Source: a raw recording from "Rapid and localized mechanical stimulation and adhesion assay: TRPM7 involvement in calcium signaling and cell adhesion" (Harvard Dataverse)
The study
The authors briefly vibrate the soft gel beside human umbilical vein endothelial cells (HUVECs) with a glass probe and measure intracellular calcium. One series varies the gel coating; the other compares siRNA against the ion channel TRPM7 with non-targeting siRNA.

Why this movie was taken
It is one of many single-field recordings, made because cells vary; this one is from the non-targeting siRNA control group (siRNA 2 days earlier, fibronectin-coated 20 kPa polyacrylamide, 37 C). It was not selected for what it shows. Left: DIC. Right: same field, YPet/ECFP ratio of the Cameleon calcium sensor (higher = more calcium), log scale: blue <=1.5, cyan 2.0, green 2.7, yellow 3.7, red >=5. Brightness follows sensor fluorescence; colour in dim areas is unreliable. Widefield, 40x, about 0.4 µm per pixel (inferred). 21 unevenly spaced frames: every 30 s from 0 to 120 s; pause for the stimulus (between frames 5 and 6, 120-198 s); about every 6 s to 239 s; then every 30 s to 479 s. The vibration (about 207 Hz, probe about 6 µm from the cell edge, then lifted) is not filmed and the probe position is not logged. Channels are smoothed and background-subtracted, with no bleach or drift correction.

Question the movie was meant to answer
Does the calcium ratio differ before and after the vibration in this control cell, and if so where and when?

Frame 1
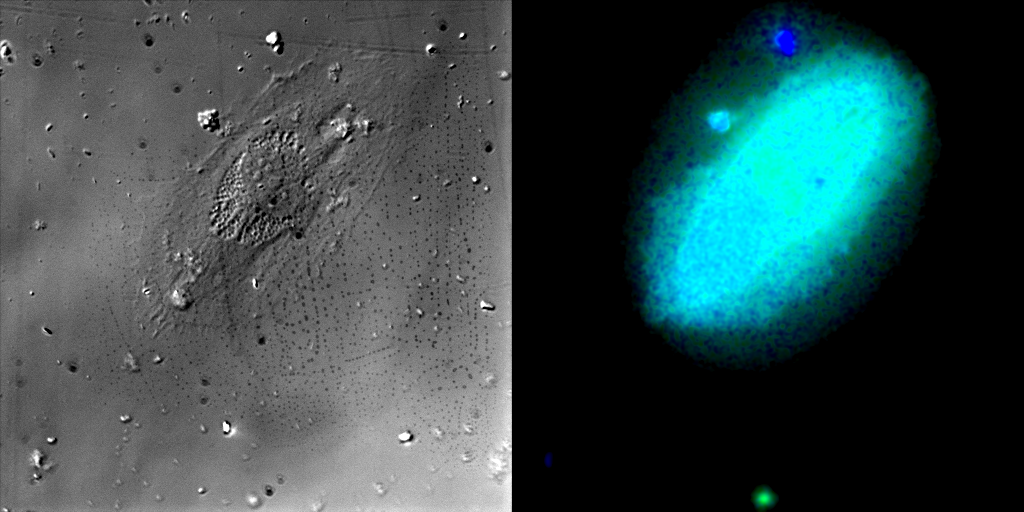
This is a single endothelial cell spread on a soft fibronectin-coated gel, gripping it through integrin adhesions linked to its actin cytoskeleton. DIC shows a thin, broad lamella around a thick central region packed with granules, probably vesicles or lipid droplets around the nucleus. Endothelial cells normally hold cytosolic calcium near 100 nM: pumps send it out across the plasma membrane and into the ER, against steep inward gradients. Opening membrane channels, or IP3 receptors on the ER, therefore raises calcium within seconds. Cameleon reports this because calcium-bound calmodulin folds onto its M13 peptide, increasing energy transfer from ECFP to YPet.

The experiment will shake the gel so that force reaches the cell through its adhesions, and ask whether calcium entry or release follows. TRPM7 is a candidate channel; with non-targeting siRNA, this cell should still express it.

Before stimulation the cell appears to be at rest. The ratio sits near 2 across the sensor-rich body, with no hotspot or wave front. It is slightly higher mid-cell than toward the lower end, a difference that may reflect thickness or background subtraction rather than calcium. The thin margin has too little sensor to judge. One frame cannot show whether this baseline is steady; the next four will test that.

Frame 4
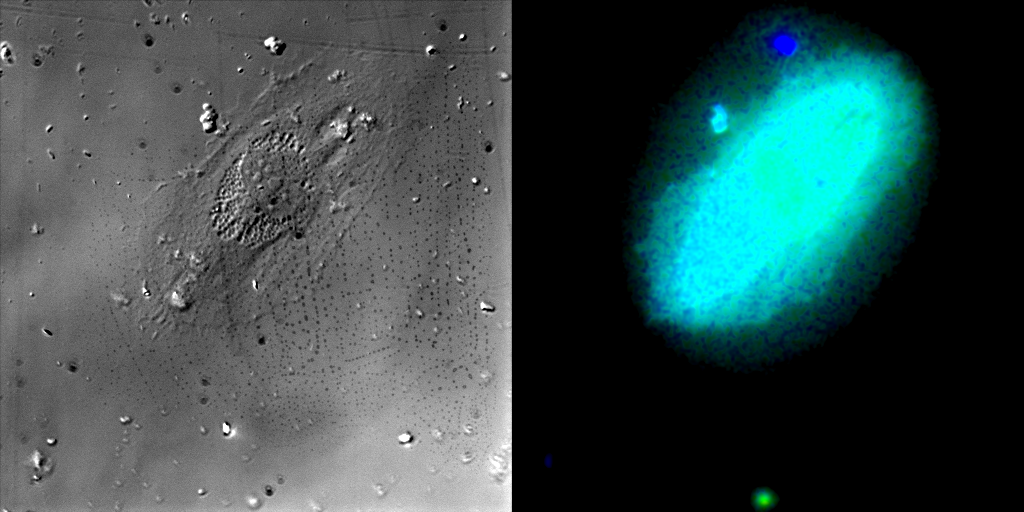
The unstimulated cell is still holding calcium near rest, with entry and leak closely matched by pumping. By the stated 30 s schedule this fourth frame falls at about 90 s rather than the labelled 72 s, still before the vibration. The ratio stays near 2, without a spike, oscillation or travelling front, though brief events could fall between frames.

The baseline is not perfectly flat: by 30 s the ratio has stepped up by about 0.02-0.04 over most of the cell, including the lower end, where it began lowest, and then it holds level to 90 s. A single small step that does not continue is a poor match for growing entry or failing extrusion, and a change in background or illumination would produce it easily. Later changes must still be judged against drift of this size.

The slightly higher ratio mid-cell stays fixed over the nucleus, about 0.06 above the granule-filled cytoplasm around it. Free calcium should even out within seconds, so this persistence favours local thickness or sensor environment over ongoing release. The granules and spread margin also hold their arrangement, giving no sign of contraction or retraction.

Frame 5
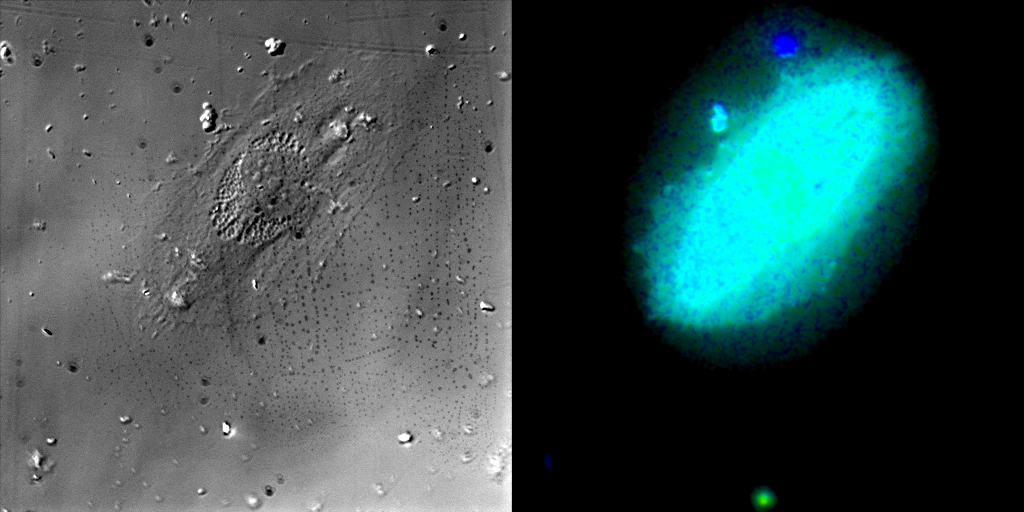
The cell reaches the end of its baseline still at rest, with calcium entry and leak balanced by pumping. By the stated schedule this fifth frame is at about 120 s, the last before the vibration. The ratio stays near 2, with no spike, hotspot or front.

The earlier drift now looks less like a whole-cell calcium rise. The lower end edges up again, but the perinuclear region does not climb with it and the upper end is, if anything, marginally lower. Cytosolic calcium diffuses and is pumped too quickly to sustain such slow, opposing changes easily, so shifting background or uneven bleaching is the likelier cause, though these small differences are close to noise.

The granules and cell outline hold their places, showing no contraction. The comparison after the pause therefore starts from a nearly steady cell: a response to force should exceed this slight drift, but one that finishes during the unfilmed 78 s would be missed.

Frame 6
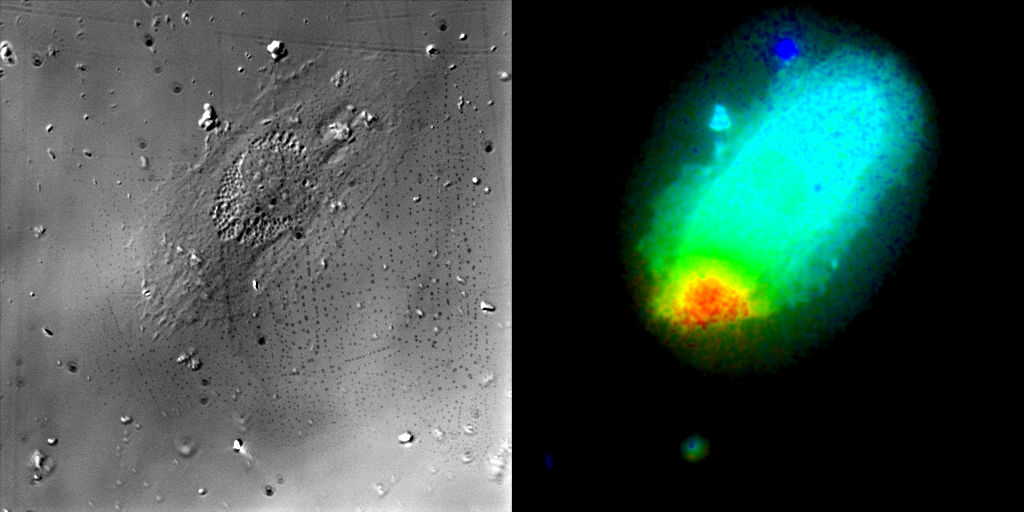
After the vibration the cell carries a steep, local calcium rise, most likely its response to the force. In this first post-vibration frame (about 198 s by the stated schedule), the ratio at the lower end has climbed from near 2 to about 4.2, peaking near 4.5, far beyond the baseline drift. It falls smoothly toward the nucleus, which is only slightly raised, while the upper end remains at rest.

Buffers and pumps normally limit how far calcium spreads, so this gradient implies an active or very recent source at the lower end. In untreated HUVECs vibrated in this way, chelating external calcium abolished most responses, while emptying the ER or blocking phospholipase C left mainly local ones (PMC3203865). This cell's rise is of that local kind, so entry at the shaken end, through stretch-gated channels with TRPM7 among the candidates, is the likely source; a contribution from nearby IP3 receptors is not excluded. A small membrane tear could look similar, though the sensor is still retained there. One frame cannot distinguish a standing gradient from an advancing wave.

Debris has been cleared from that end, suggesting, without proving, that the probe acted nearby. The granules and cell outline hold, so no contraction is evident yet.

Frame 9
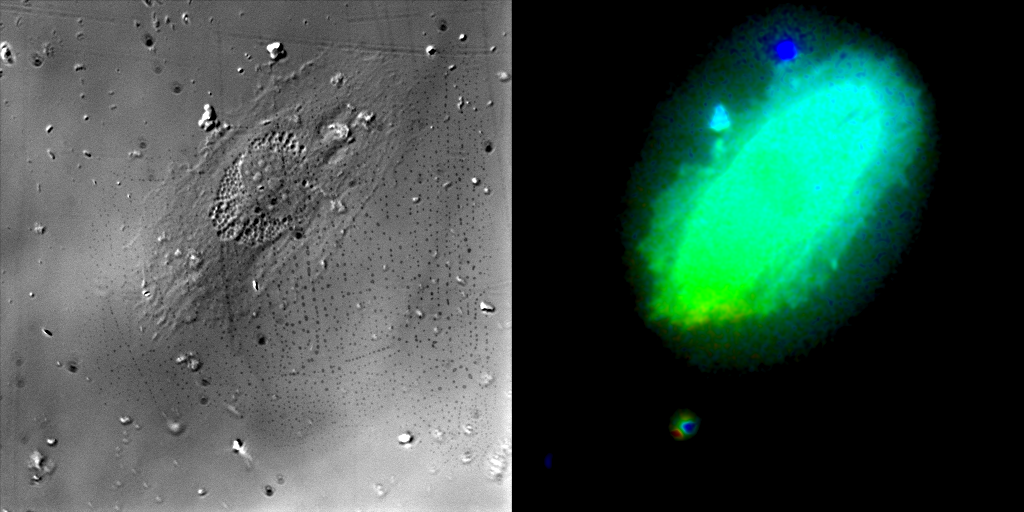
The calcium source at the lower end is weakening or shutting off, and the cell is spreading and clearing what entered. By the stated schedule this interval lasts only about 17 s (roughly 198-215 s). In the first 6 s the hottest patch falls only from about 4.2 to 3.8, the lower margin holds near 3.5, and the neighbouring cytoplasm rises, so the ratio averaged over the cell still increases. A little entry may therefore continue to about 204 s. The steepest fall follows, from 3.8 to 3.1 over the next 6 s, then to about 2.8 by 215 s.

Meanwhile calcium moves up the cell. The region around the nucleus rises by about 0.1 and the upper end slightly, while the high part of the gradient shrinks back toward the lower end. A self-amplifying IP3-receptor wave should carry a steep, high front onward, whereas here the gradient flattens as it broadens, as expected for buffered diffusion. This argues against a wave while filming, but not against local IP3-receptor release during the unfilmed gap. After 204 s the cell-wide average also drops, so removal into the ER and out across the plasma membrane has probably begun alongside the spreading.

The highest ratio now lies along the lower margin, perhaps from residual entry there, although dim sensor makes that edge less reliable. Channel closure or resealing of a small tear would both fit. DIC shows no contraction, retraction or blebbing.

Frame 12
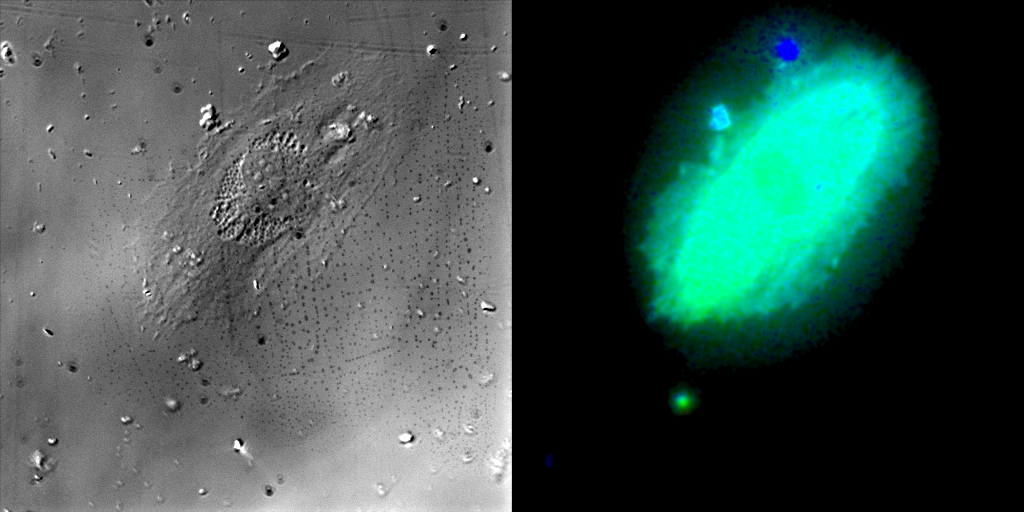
The cell is removing calcium faster than it spreads, and is returning toward rest. Over these roughly 19 s (about 215-234 s by the stated schedule), the lower end falls from about 2.8 to 2.3, and the cytoplasm between it and the nucleus falls too. The upper end, still near 2, shows no matching rise. Redistribution alone would not readily lower both regions, so this supports net removal, probably by plasma-membrane pumps and exchangers plus ER uptake, which the sensor cannot tell apart.

The high rim along the lower margin fades until it matches the cytoplasm just inside, so any residual entry there is closing. A lasting leak seems unlikely, although a quickly resealed tear remains possible: HUVECs wounded by laser reseal within about 30 s when calcium is present (PMC10161044).

The nucleus still reads about 0.08 above the surrounding cytoplasm, close to its excess before stimulation, and it has risen and begun to fall in step with that cytoplasm. Nuclear calcium can clear more slowly because it must leave through the nuclear pores, but the absence of a visible lag favours sensor environment. DIC shows no contraction or retraction.

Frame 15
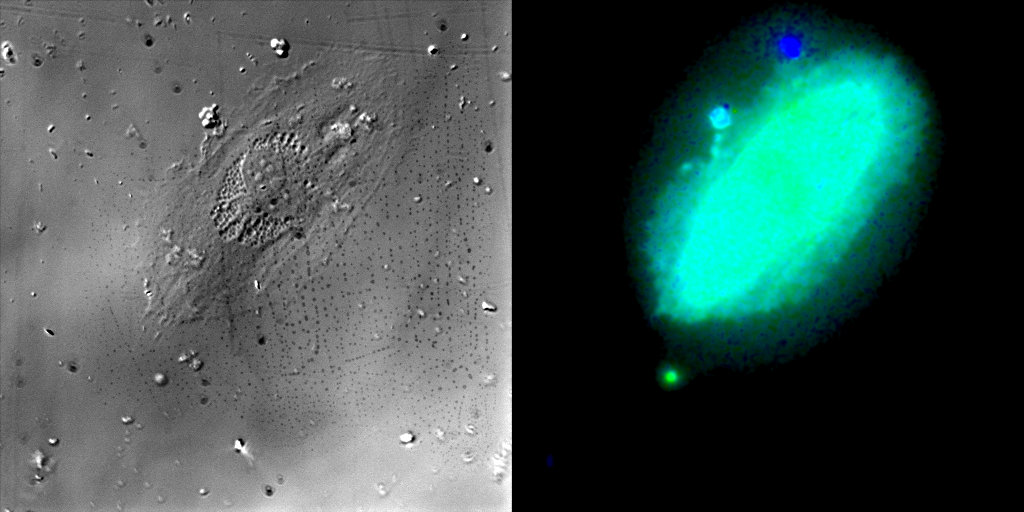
The cell has largely restored its resting calcium, so extrusion and ER uptake have outpaced any remaining entry. By the stated schedule this interval lasts about 65 s (roughly 234-299 s). The lower end falls from about 2.3 to 2.1, leaving almost no end-to-end gradient. A faint excess at its tip persists at about 269 s but is nearly gone by 299 s, so the last part of recovery is slower than the initial drop. This is expected as the gradient flattens and the pumps approach balance with the resting leak.

No second cell-wide spike or travelling front appears, which argues against a lasting membrane leak, but closed channels and a resealed tear remain equally possible. Two small local rises do appear. At about 269 s a patch on the thin flank beside the lower end goes from near 2.15 to 2.37 and then falls back to about 2.2, and at 299 s a patch near the upper end goes from 2.06 to 2.25. They could be brief entry or store release at single sites, but each is small. The two channels are also slightly misregistered in the 269 s frame, and drifting fluorescent debris could contribute, so confidence is low.

The nuclear region stays slightly high after the cytoplasm has settled, favouring sensor environment over slow nuclear clearance. DIC shows no contraction, blebbing or retraction: the calcium rise has left no visible change in shape.

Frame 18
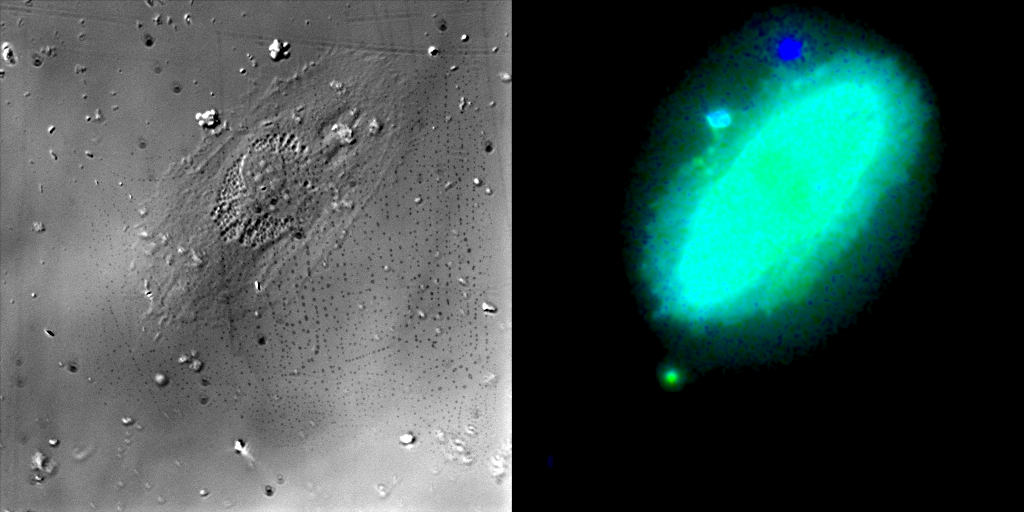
The cell has finished recovering from the large rise and is holding calcium close to rest, with pumping again matched to the basal leak. By the stated schedule this interval runs from about 299 to 389 s. The lower end settles slightly above 2, again marginally below the mid-cell. That restores the shallow pattern seen before stimulation, so the source there appears closed or sealed. Most of the cell nevertheless levels off about 0.1 above its pre-stimulus ratio. That could be a slightly higher resting calcium or a shift in background, which a ratio without calibration cannot separate.

The ratio dips by about 0.06 across the whole body at about 329 s, then partly returns. Such a small, nearly simultaneous shift is more likely measurement fluctuation than a genuine undershoot from overactive pumps. No cell-wide spike, oscillation or wave appears, though 30 s sampling could miss a short one. The thin flank beside the lower end falls to about 2.1 at 329 s, but at 359 and 389 s reads near 2.25 again, about 0.1 above its surroundings, so a weak local source there is possible.

The slight nuclear excess persists, further supporting sensor environment rather than delayed clearance. The granules and cell outline keep their arrangement, with no contraction, blebbing or retraction. This sustained recovery argues against serious membrane damage, but does not identify the entry route or establish a role for TRPM7.

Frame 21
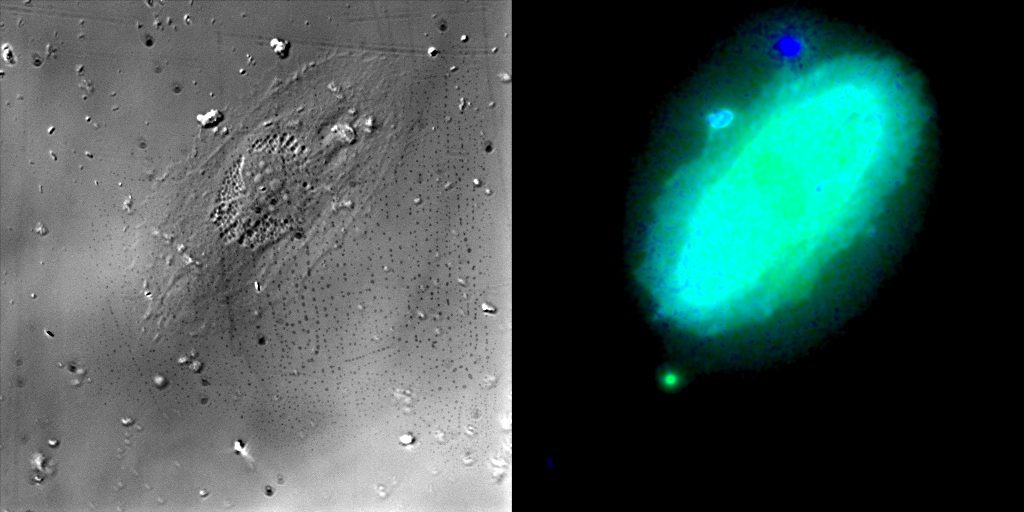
The cell stays at its recovered resting state to the end of the recording, with calcium entry and leak balanced by removal. From about 389 to 479 s by the stated schedule, the ratio remains near 2.1 from end to end, about 0.1 above its level before stimulation, with no further trend. The thin flank beside the lower end stays about 0.1 above its surroundings, an excess it did not have at baseline. Weak local entry could sustain it, but sensor is dim there and an altered background is as likely. No second cell-wide spike or wave is caught.

So this control cell did differ before and after vibration: the rise was strongest at the lower end, already present in the first frame after the pause, and about nine-tenths gone within the next 40 s of filming. The source at the lower end did not visibly restart, and pumps could clear the load, so any membrane tear must have resealed.

DIC shows no contraction or retraction. Whether TRPM7 carried the entry needs comparison with the knockdown cells.

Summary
This endothelial cell holds cytosolic calcium low by matching entry and leak with pumping, and grips its gel through adhesions that can pass force to the membrane and cytoskeleton. All times follow the stated schedule.

From 0 to 120 s the cell rested, with a Cameleon ratio near 2 and only slight drift. In the first frame after the unfilmed vibration (198 s), calcium was high at the lower end, ratio about 4.2, falling smoothly toward the nucleus and reaching baseline at the upper end. A local source had therefore been active then or just before: channel entry, store release or a brief membrane tear.

The cell-wide average rose slightly further to 204 s, then fell. By 215 s the lower end was near 2.8 while the mid-cell had risen, so calcium was spreading. By 234 s both were falling, which indicates net removal, probably by plasma-membrane and ER pumps. About nine-tenths of the rise at the lower end was gone by 239 s, and the gradient was nearly gone by 299 s. The cell then held steady to 479 s, about 0.1 above its starting ratio. DIC showed no contraction or retraction.

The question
Yes: the ratio differs clearly before and after the vibration. At 198 s the third of the cell nearest the lower end is up by about 1.0, the middle third by less than 0.1 and the far third not at all; the latter two then rise by less than 0.2 and 0.1 above baseline. By the criterion used for this assay, a far-side rise at least half the near-side rise, this is a local rather than a global response (PMC3203865). The five baseline frames (0-120 s) stay near 2. The next frame (198 s, labelled 120 s) shows the rise, the frames to 239 s show most of the decay, and those from 299 s show recovery.

The movie answers where and when only partly. Onset, true peak and starting point fall in the unfilmed 78 s, and the probe position is unknown. With one cell and no unvibrated or knockdown comparison here, it cannot prove that vibration was the cause or identify TRPM7. Two other non-targeting cells from the same dataset also rose most at one end after the pause, which makes a coincidence less likely.

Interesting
1. Calcium stayed strongly polarised, and no filmed frame showed a regenerating wave. In untreated HUVECs 80% of responses were global, and emptying the ER or blocking phospholipase C left mainly local ones (PMC3203865). This cell may therefore have admitted calcium without recruiting IP3 receptors across the cell. I am confident of the gradient and moderately confident of this reading, since early release was unfilmed. Test: image continuously through vibration, with a sensor in the ER lumen to see whether stores empty.

2. The lower margin kept the highest ratio while the cell body was already recovering, then faded by 234 s. Channels may have closed gradually, or a small tear resealed. Confidence is low because sensor is dim there. Test: add a membrane-impermeant dye, and compare a membrane-targeted calcium sensor with and without channel blockers.

3. Small local rises appeared late: on the thin flank beside the lower end at 269 s and from 359 s onward, and once near the upper end at 299 s. They may be weak local entry or release, but misregistered channels, background or drifting debris could contribute; low confidence. Test: image at 1 s or faster after recovery, with simultaneous capture of both channels.

4. The nuclear region read about 0.06-0.09 above its surroundings before, during and after the response, and followed them without a visible lag. In HeLa cells, calibrated sensors find nuclear and cytosolic calcium alike at rest and on stimulation (PMC8467696), which favours a different sensor environment or thickness here; moderate confidence. Test: calibrate nuclear and cytosolic Cameleon separately with ionophore at fixed calcium.

